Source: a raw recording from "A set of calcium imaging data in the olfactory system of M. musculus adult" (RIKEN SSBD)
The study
In vivo two-photon GCaMP imaging of the adult mouse olfactory system, from sensory neurons to mitral/tufted cells, comparing activity during nasal airflow (natural breathing, artificial sniffing or continuous flow) and during odors at several dilutions.

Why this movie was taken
It is one trial of a series pairing benzaldehyde or valeraldehyde (1:100) with periodic or continuous airflow. The file labels imply benzaldehyde 1:100 with continuous airflow replacing sniff pulses; the odor itself may be pulsed. The cells are mitral/tufted cells, inferred to be dendrites in glomeruli; GCaMP variant not recorded. Both panels show the same 509 x 24 µm strip (0.66 µm per pixel, enlarged 3x). Top, gray: fluorescence. Bottom: dF/F against the mean of 47-52 s, blurred; black no change, red +30%, yellow +80%, white +150% or more, blue -25%, cyan -50%. The 207 frames, 0.106 s apart (each the mean of 3 scans), cover 47.0-68.8 s of a 76 s recording. Odor onset, about 54 s, is only inferred from sampled trials of the series; its end is unknown. Motion and bleaching are uncorrected, detector offset is not subtracted, and no breathing trace is supplied. The trial was not chosen for its content and may be uneventful.

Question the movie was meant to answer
Does fluorescence along the strip change around the odor period under continuous airflow, and if so where, when and in which direction?

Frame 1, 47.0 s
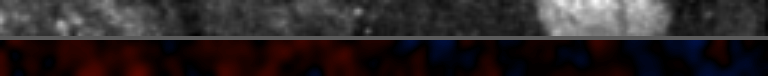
The strip probably crosses the glomerular layer of the olfactory bulb, where mitral and tufted cells send their apical dendrites into glomeruli. Each glomerulus normally collects axons from sensory neurons expressing one odorant receptor. Those axons release glutamate onto the dendritic tufts, calcium enters as the tufts depolarise, and GCaMP brightens. Periglomerular and short-axon cells can oppose this drive, so an odor may excite some glomeruli and suppress others. Airflow matters because sniffing delivers odor in pulses, and in other work sensory neurons also respond to the mechanical force of air. Continuous flow removes that rhythm, so this trial asks whether odor still moves dendritic calcium, and in which direction.

At 47 s, before the inferred odor onset, no dendrites are responding. One compartment nearly 90 µm wide, a plausible glomerulus, is about twice as bright as the dim neuropil beside the punctate end. In another trial of this strip with the same odor and airflow labels, those two compartments are about equally bright at rest, so dense labelling alone cannot explain the difference. Its tufts probably hold raised resting calcium here, though a slightly different focal depth is possible. Dimmer, granular neuropil with small puncta fills much of the rest, with darker gaps probably marking glomerular borders or vessels. Departures from baseline are weak and patchy, as expected from noise, drift or modest spontaneous activity.

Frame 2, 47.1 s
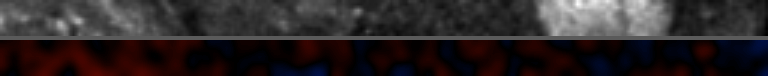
The mitral and tufted dendrites remain at rest, with no glomerulus starting a response in this tenth of a second. The bright, probably glomerular compartment keeps its brightness and outline, and its dF/F stays a weak mixture of both signs, so its tufts show no coordinated calcium entry or loss.

The dimmer neuropil between the punctate end and the middle loses its faint positive signal, from about 4% to 1%, and becomes patchy around zero. GCaMP signals in dendrites usually take a few tenths of a second or longer to decay, so a change this small and quick is probably photon noise, perhaps with a little spontaneous activity. The puncta move by less than 0.1 µm, so sideways tissue movement is not the cause. The punctate neuropil at the end farthest from the bright compartment stays about 5% positive in both frames. That could be slightly raised resting calcium, but drift or a small focus shift would look the same, and two frames cannot separate them. This scatter is the background that any odor response must exceed.

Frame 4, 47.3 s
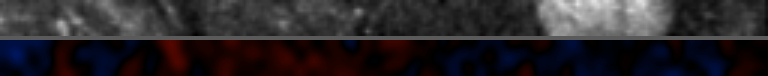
The mitral and tufted dendrites are still at rest, and the punctate compartment shows a small fluctuation of its own. It stays about 5% positive until 47.2 s, then falls to just below baseline within a tenth of a second. Both its extreme edge and the neuropil with oblique processes take part, while some puncta and an oblique, process-like streak stay positive. Fine structures sliding sideways would leave paired gains and losses at their edges, but the puncta hold their place to within 0.1 µm. The other compartments do not share the dip, which tissue movement would probably affect together. A brief lapse in weak spontaneous activity among dendrites of one glomerulus fits better, although noise and a slight change in focal depth can add to it.

The dim neuropil next to it turns faintly positive, within the range of earlier flicker. The bright glomerulus keeps its brightness and stays near or just below baseline, so its tufts show no coordinated response.

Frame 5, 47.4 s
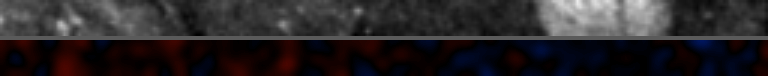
The dendrites remain at rest; the negative patches in the punctate neuropil farthest from the bright glomerulus have mostly reversed. Within a tenth of a second that region returns to about 2% above baseline, and the narrow positive band along the oblique streak fades. The structures have not shifted sideways, so tissue sliding away and back does not explain the dip and recovery. Weak spontaneous calcium activity confined to this compartment is plausible, because a GCaMP rise can be this quick, but a change of a few percent over two frames is also within reach of photon noise.

The bright glomerulus holds its brightness and outline, with dF/F still close to zero or slightly negative, so its tufts show no shared calcium change. The dim neuropil midway along keeps patchy, weak positive signal, and the neuropil beyond the bright glomerulus stays mixed, all within the earlier flicker.

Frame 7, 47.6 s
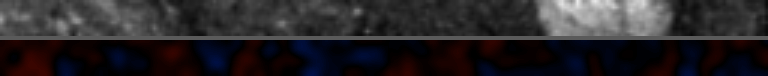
The dendrites stay at rest, and the punctate neuropil farthest from the bright glomerulus repeats its small flicker. It is weakly positive, about 3%, at 47.5 s, then breaks into mixed patches by 47.6 s as its brightest puncta dim and a small negative patch appears near them. The dim neuropil next to it eases from about 2% to just below zero, while the middle compartment and the bright glomerulus hardly change. Changes of one to three percent in a tenth of a second are close to the noise, so they need not mean that GCaMP has released calcium in several glomeruli at once. The puncta again stay in place to within 0.1 µm; a slight change in focal depth cannot be excluded.

This second dip follows the first by about 0.3 s, which might reflect a breathing-related influence, but two dips do not establish a rhythm. The bright glomerulus keeps its outline and remains near baseline, so its tufts show no shared calcium change.

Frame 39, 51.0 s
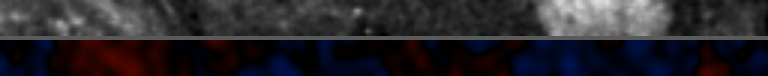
The mitral and tufted dendrites are still without an evoked response more than three seconds on, but the punctate end fluctuates weakly on its own. It lies about 4% below baseline near 50-50.3 s and rises to about 6% above it at 50.9 s. Its extreme edge then loses that signal within a tenth of a second, while the adjoining neuropil with oblique processes stays raised, so the two parts may belong to different dendrites or even different glomeruli. The puncta stay within about 0.1 µm of their position, and fluctuations within a compartment rise and fall together without matching those of its neighbours. Weak spontaneous activity shared by the tufts of one glomerulus would do this, whereas tissue movement would probably disturb several compartments together. Noise contributes, and no steady rhythm emerges that would point to breathing.

The bright glomerulus keeps its outline and internal texture. Its weak negative signal at 51.0 s is not suppression, because it was faintly positive 0.2 s earlier.

These frames belong to the dF/F baseline, so they show that resting fluorescence is roughly stable, not how the dendrites respond to odor.

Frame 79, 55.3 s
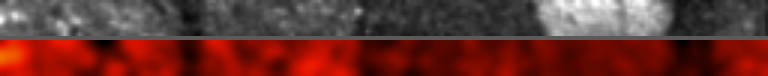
The mitral and tufted dendrites are now responding, shortly after the inferred odor onset, and calcium rises in a sequence across all the compartments. Until then fluorescence had only sagged by 1-4% along the strip. At 54.6 s the neuropil between the punctate end and the middle is already about 23% above baseline, while the bright glomerulus dips to about 10% below. The punctate end jumps 0.1 s later and peaks near +100% at 54.9 s. The middle compartment, the bright glomerulus and the neuropil beyond it follow, reaching about +22%, +18% and +23% by 55.1-55.2 s. The puncta stay in place and the response stops at an oblique border, so calcium entry fits better than movement. Different receptor sensitivities probably set the different latencies.

The first compartment returns almost to baseline by 55.2 s and rises again by 55.3 s, as the punctate end falls to about 22%. Losing that much in 0.3 s shows that calcium clears, and GCaMP releases it, quickly in these dendrites. Pulsed odor or breathing could drive the second rise, but one repeat proves no rhythm. The bright glomerulus may be inhibited briefly before its own excitation; its rise comes later than the punctate end's, so light scattered from there is not enough to explain it.

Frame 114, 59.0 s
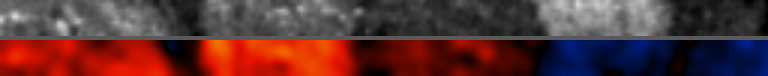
The glomeruli now cycle in a fixed sequence, repeating every 0.60 s since the response began. In each cycle the compartment next to the punctate end peaks first, near +35-40%, the punctate end about 0.2 s later and the middle compartment about 0.2 s after that. From 58.3 to 59.0 s the first falls from about +34% to just below zero and recovers, the punctate end peaks near +74% at 58.5 s, and the middle one reaches about +28% at 58.8 s. Borders stay fixed while neighbours move in opposite directions, so calcium entry and clearance explain the changes.

The drive is being reshaped as it repeats. Peaks at the punctate end shrink from about +100% to the mid-70s, probably by adaptation, whereas those of the middle compartment stay near +14% until 57.6 s, then roughly double from 58.1 s, perhaps through recruited excitation or waning inhibition.

No steady 0.6 s rhythm was resolved at rest, so odor arriving in pulses is a likelier pacemaker than breathing. The bright glomerulus has lost its early rise and averages only about 4% below baseline, with a weak ripple that dips as the first compartment peaks. Short-axon cells, which link glomeruli in other work (PMC6565375), could inhibit it then, but its own later excitation would give the same timing.

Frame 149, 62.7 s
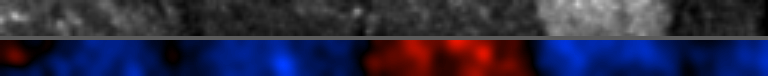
The odor-evoked rhythm has ended, and calcium remains raised only in the compartment beside the bright glomerulus. The compartment next to the punctate end gives its last peak at 60.1 s and the punctate end at 60.4 s; both are below baseline by about 60.8 s. Stopping together after ten beats fits the end of odor delivery better than separate adaptation. The first undershoots to about -15% at 61.3 s and recovers to -11 or -12%, while the punctate end stays about 5-13% below baseline. Lingering inhibition or calcium clearance below the resting level could produce this.

The middle compartment keeps growing during the rhythm, reaches its largest peak, about +36%, at 60.7 s, and then stays at +13 to +20% with a swell to nearly +30% at 62.5 s. Its dendrites may receive slow-decaying input or be released from inhibition as other glomeruli quiet. In other work, glomerular activity in mitral and tufted dendrites also outlasts the odor by seconds (PMC13066794).

The bright glomerulus averages about 4% below baseline during the last beats, then falls to about -10% as the rhythm stops and -13% by 62.7 s. A fall timed to the end of the rhythm suggests lost excitation or inhibition better than steady bleaching, though a focus change remains possible.

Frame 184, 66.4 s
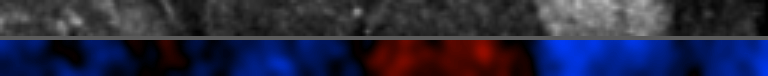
The system is settling after the odor-evoked response, but one glomerulus still holds calcium well after its neighbours stopped. The middle compartment fades unevenly, from swells of about +28% near 63 s to +24% at 65.2 s and +19% at 65.9 s, reaching about +9% at 66.4 s. Its fixed border argues for genuine dendritic calcium, perhaps sustained by slowly decaying input or lingering odor. The ripples do not continue the regular 0.6 s rhythm.

The punctate end and its neighbour still do not cycle. The neighbour stays about 9% depressed, while the punctate end recovers to within a few percent of baseline, with faint positive patches near the oblique processes that come and go within the resting flicker.

The bright glomerulus dips to about -19% at 62.9 s, rebounds to -9% at 63.3 s, then sinks to about -17% by 64.2 s and levels off at -17 to -20%. The rebound and plateau do not look like steady bleaching. Loss of a high resting calcium, through inhibition or less tonic input, is possible; a change in focal depth is not excluded. Its larger fall than in dim neuropil does not prove selective inhibition, because unsubtracted detector offset mutes dF/F more where fluorescence is weak.

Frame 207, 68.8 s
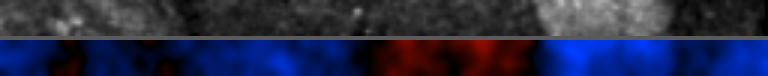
The dendrites have nearly settled by the end of the clip, with only a weak calcium elevation left in the middle compartment. It falls to about +3-4% at 68.2-68.3 s, rises to about +12% at 68.4 s, then ends near +8%. Its sustained input is probably fading, and the ripple is too close to the flicker to count as a renewed rhythm.

The compartment next to the punctate end stays about 10% depressed. The punctate end dips to about -12% at 68.6 s and returns to -6% by 68.8 s, within the range of its weak resting fluctuations and noise.

The bright glomerulus stays about 15-21% below baseline without clearly deepening. Lasting inhibition, loss of raised resting calcium and a focus change remain unresolved; steady bleaching alone does not fit a fall that started as the rhythm stopped and then levelled off.

Across the trial, then, all the compartments were excited at first after the inferred onset. Three cycled strongly every 0.60 s until about 60.7 s, one of them staying raised afterwards, while the bright glomerulus and the neuropil beyond it only rippled and then fell. Without a no-odor trial, the odor's own contribution cannot be fully separated from that of the air carrying it.

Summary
Sensory axons drive mitral and tufted dendrites inside glomeruli, while local interneurons can oppose them; GCaMP reports the resulting calcium. From 47 to 54.5 s no response was evoked. Weak fluctuations of a few percent rose and fell together within each compartment but independently between compartments, which suggests slight spontaneous activity better than tissue movement. At 54.6 s calcium rose first beside the punctate end, 0.1 s later in the punctate end itself (about +100% at 54.9 s), and by 55.1-55.2 s in the middle compartment, the bright glomerulus and the neuropil beyond it (about +18 to +23%). Three compartments then cycled every 0.60 s in a fixed order for about ten beats. The punctate end's peaks shrank to about +74%, while those of the middle compartment grew from +14% to +36%. By 60.8 s the first two had stopped and lay below baseline, whereas the middle one faded slowly to about +8% at 68.8 s.

The bright glomerulus dipped 10% at 54.6 s, rose to +18%, then rippled near or just below baseline until about 60.6 s. It fell as the rhythm ended, rebounded briefly to -9% at 63.3 s, and levelled off at -15 to -21% from about 64 s.

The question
Yes, along the whole strip and in both directions. All compartments rise between 54.6 and 55.2 s; three keep a large 0.60 s rhythm until about 60.7 s; one then stays raised, while the others lie below baseline. The comparison trials help with the cause. With periodic airflow the same strip cycles every 0.6 s before odor, up to about ±20% beside the punctate end; with continuous airflow no such steady rhythm is seen before or after the response. Continuous flow has therefore probably removed the air-driven rhythm, and the rhythm seen here is most likely paced by pulsed odor. Odor timing was not recorded and no blank trial was available. Excitation is clear; suppression of the bright glomerulus is plausible but unproven, because focus was not controlled.

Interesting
1. Neighbouring glomeruli cycle out of phase, and their order seems to depend on odor. In both continuous-airflow benzaldehyde trials the bright glomerulus peaks about 0.1 s after the punctate end; in both valeraldehyde trials it peaks about 0.1 s before it. Receptor sensitivity and local inhibition could set such a timing code. The phases are clear, but two trials per odor are few. Record odor concentration and respiration, and repeat with steady odor.

2. The middle compartment grows during the rhythm and stays raised for seconds afterwards. The other continuous-airflow benzaldehyde trial shows the same, and the valeraldehyde trials do not, so this looks odor-specific. Lingering odor, slow-decaying input or disinhibition could sustain it; post-odor glomerular activity lasting seconds is known in mouse (PMC13066794). Image sensory axon terminals alongside the dendrites, and block local inhibition.

3. The bright glomerulus may have started from raised resting calcium. Here it rested about twice as bright as the compartment beside the punctate end and rose only 18%; in the other continuous-airflow benzaldehyde trial the two were about equal at rest and it rose about 116%. A tonic drive that leaves little headroom, then wanes or is inhibited after the odor, would explain both the small rise and the late fall. In the continuous-airflow valeraldehyde trials it also drops, by about 25-30%, when the rhythm stops, and in one it partly recovers, which steady bleaching would not do. Focal depth may differ between trials. Repeat with a calcium-independent reference label, blank-odor controls and GABA receptor blockers.

